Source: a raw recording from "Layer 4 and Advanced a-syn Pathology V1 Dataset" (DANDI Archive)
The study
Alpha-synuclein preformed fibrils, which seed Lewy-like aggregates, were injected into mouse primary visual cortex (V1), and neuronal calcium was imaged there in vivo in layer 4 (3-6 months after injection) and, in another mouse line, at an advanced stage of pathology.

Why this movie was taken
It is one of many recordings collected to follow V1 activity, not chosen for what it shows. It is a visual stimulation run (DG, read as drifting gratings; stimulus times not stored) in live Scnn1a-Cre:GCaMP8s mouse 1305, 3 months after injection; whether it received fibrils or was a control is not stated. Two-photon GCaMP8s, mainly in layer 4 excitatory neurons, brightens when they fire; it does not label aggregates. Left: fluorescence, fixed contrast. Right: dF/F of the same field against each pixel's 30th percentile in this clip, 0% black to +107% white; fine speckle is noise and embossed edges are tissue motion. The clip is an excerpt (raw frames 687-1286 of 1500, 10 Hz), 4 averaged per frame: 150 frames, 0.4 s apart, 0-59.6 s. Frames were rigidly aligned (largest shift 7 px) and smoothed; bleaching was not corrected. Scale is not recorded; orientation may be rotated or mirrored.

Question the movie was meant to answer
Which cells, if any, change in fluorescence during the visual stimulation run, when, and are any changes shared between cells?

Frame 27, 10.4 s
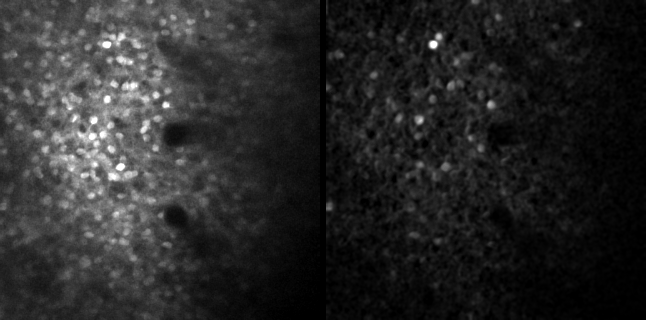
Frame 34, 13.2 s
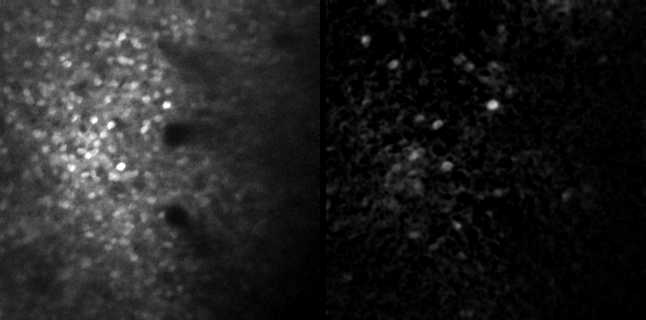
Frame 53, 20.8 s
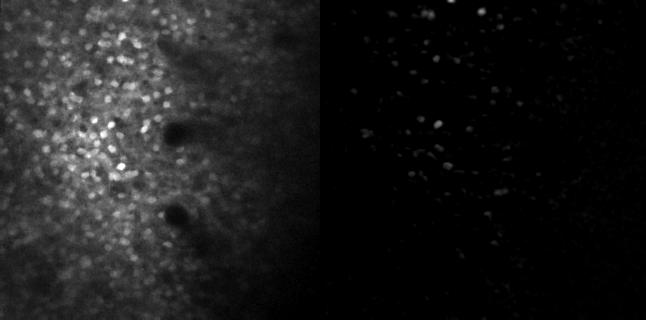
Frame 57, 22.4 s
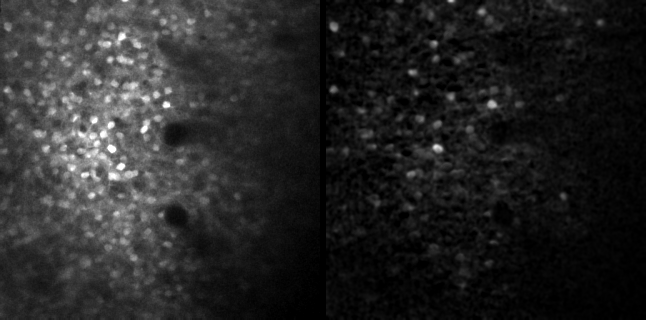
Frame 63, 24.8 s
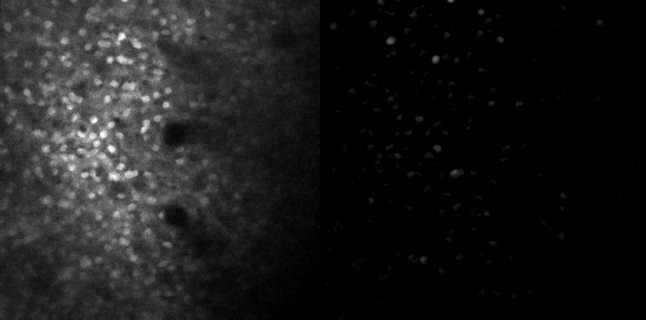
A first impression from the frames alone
A multi-cell layer 4 ensemble seen at 10.0-10.4 s appears to reassemble from about 47 s. Seen: comparing the close-ups at 10.0-10.4 s with those at 47.6-50.8 s, about six or seven active somata fall on the same sites relative to each other and to the vessel. They include the top neuron, the upper-patch neuron, the pair on its vessel side, the near-centre neuron and a cell beside the vessel. Several are active together again at 56.0-59.6 s. The earlier notes stressed changing partners for the top site, but the partner set overlaps more than they said. The recurrence is not exact: the vessel-side neuron belongs to the first event only, and the upper-patch neuron is weak the first time and near maximum the second. Inference: the same grating may have returned, or a recurrently connected or spontaneous assembly may have reactivated with different gain.

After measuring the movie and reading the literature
Half an active cell group returns 40 seconds later
In one movie of a mouse's visual brain area during a stimulus run, 11 of the 20 cells active at 10 seconds were active together again at 50 seconds, more than chance predicts, but whether the same moving stripes came back cannot be told because the stimulus times were not stored and such returns also occur in movies labelled spontaneous.

The first reader saw layer 4 neurons active at 10.0-10.4 s come together again from about 47 s. What is seen, in this one movie, is a partial return. Of 20 cells active at 10.0-10.4 s, 11 are active again at 50.0-50.8 s, where shifted traces give 4.2 (p=0.0005; not significant at the strictest threshold, where 5 cells remain). They are the same somata. With slow trends removed, the best distant match to the 10 s pattern is at 50.8 s (r=0.36, 0 of 1000 shifts), with or without the brightest neuron.

The timing needs correction. The 47.2-48.4 s overlap is marginal and vanishes after filtering (r=0.03, p=0.28). It rides on a slow late rise: 22 of 244 cells are higher after 46 s, 8 lower. The vessel-side neuron also fired at 0-8, 13 and 22 s, so its absence late is not specific. Nine of 20 cells do not return.

The cause is untested. Stimulus order is missing, and the tests I could run do not settle it. In favour of a grating, a 4.0 s rhythm of population similarity appears in 4 of 4 grating movies and 0 of 2 spontaneous ones, and survives motion regression and removal of global brightness. I infer that it is the trial clock. It has no sound within-movie p value, and simpler folding did not detect it in this movie. The two events lie about ten cycles apart, but one pair would land on the clock about 30% of the time by chance.

Against it: spontaneous movies pass the same trial-partner test (3-7 and 11-13 of 15 epochs, against 5-11 here). The other 40 s pairs do not match consistently. After motion regression the 22 s trial becomes the best partner at most phases. A return of the same or a similar grating is therefore the likeliest of several accounts, at about 50%, with slow state, an internal assembly and motion sharing the rest.

Averaging four raw frames cannot have produced the clock, since spontaneous movies were processed identically. The 60 s excerpt holds only 15 cycles, too few to learn tuning. Display clipping affects 33 of 247 ROIs, so the reported gain change of the brightest cells is not secure.

Partial recurrence of cell groups to gratings and spontaneously is established in layer 2/3 (PMC8376248), and population vectors decode repeated gratings (PMC4338011). What remains is one instance in layer 4. Treatment is not stated, so nothing bears on synuclein.

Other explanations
1. Slow state or arousal (about 25% as main cause): 22 of 244 cells are higher by >0.15 at 46-59.6 than at 38-44.4 s, 8 lower. It best explains the 47-49 and 56-60 s overlap. Against: the 50.8 s match survives high-pass filtering. No running or pupil record, so untested.
2. Internally generated assembly (about 15%): recurrence beyond shift nulls is as common in the 2 spontaneous movies (64 and 90% of frames; epochs). Against: only the 4 s clock, which does not tie this pair to a stimulus identity.
3. Motion or focus (about 9%): residual shifts under 0.5 px, but regression lowers the 50 s match (0.23 to 0.16-0.17) and changes the best partner. The strongest trial pairs (14/42, 2/14; and 11/39) lie near visible motion. Motion has some power at 4 s in other6, other3 and other2 (up to 10 times median in other3) but not in main (1.3, 0.2), and regression leaves the clock. Axial focus was not measured.
4. Light leak, clipping or averaging (about 1%): the 4 s brightness change is multiplicative (8.5-9.6% in dark, mid and bright pixels; 2.6 against 71 units). Averaging is the same in spontaneous movies, which lack the clock.
5. Fibril pathology: untestable, treatment not stated.

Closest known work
Nearest, PMC8376248 (opened in passages): layer 2/3 ensembles in mouse visual cortex, spontaneous and evoked by 2 s drifting gratings, recur above shuffled data with partly changing membership. Same: partial recurrence of coactive cells by two-photon calcium imaging. Differs: layer 2/3, known stimulus, many repeats, days. Left as new: nothing beyond one instance in layer 4.
PMC4338011 (opened in passages): moving gratings in 8 directions, 8 repeats, decoded from single-trial population vectors. Same: repeated stimulus gives similar vectors. Differs: known stimulus, anaesthesia comparison.
PMC7092962 (opened in passages): about 90% of layer 4 cells in mouse V1 respond to gratings. Does not address ensembles.
PMC8643497 (opened in passages): fibril-seeded mice have raised pairwise correlation in S1 during whisking. Different area and task.
PMC11015011 (abstract opening only): visually evoked ensembles with activated and inactivated cells.

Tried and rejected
- Trial-partner shuffle as evidence for the stimulus: rejected, since spontaneous movies pass it too.
- "Exact ten-cycle repeat": rejected as a rule; the other 40 s pairs range from -0.17 to 0.20 at the same phase.
- Hypergeometric overlap (p near 1e-7): ignores each cell's activity rate; replaced by circular shifts.
- Circular-shift null for the 4 s comb: gave p=0.16, 0.11, 0.998, 0.09 in the four grating movies. It is not a fair null, because shifts keep each cell's own rhythm, so it leaves the clock without a within-movie p value; the evidence is 4 of 4 against 0 of 2.
- Folding the mean rise: a period near 4 s was significant in other3 and other6 only; main p=0.27, best 3.94 s; other2 p=0.48, best 2.58 s.
- Same cells in other movies of this mouse: fields do not match.
- Top neuron alone as cause: removing it changes nothing.
- Unfiltered correlation: inflated at 47-49 s by the slow late rise.
- Not run because not available: the full 1500 raw frames, stimulus order, running, pupil.

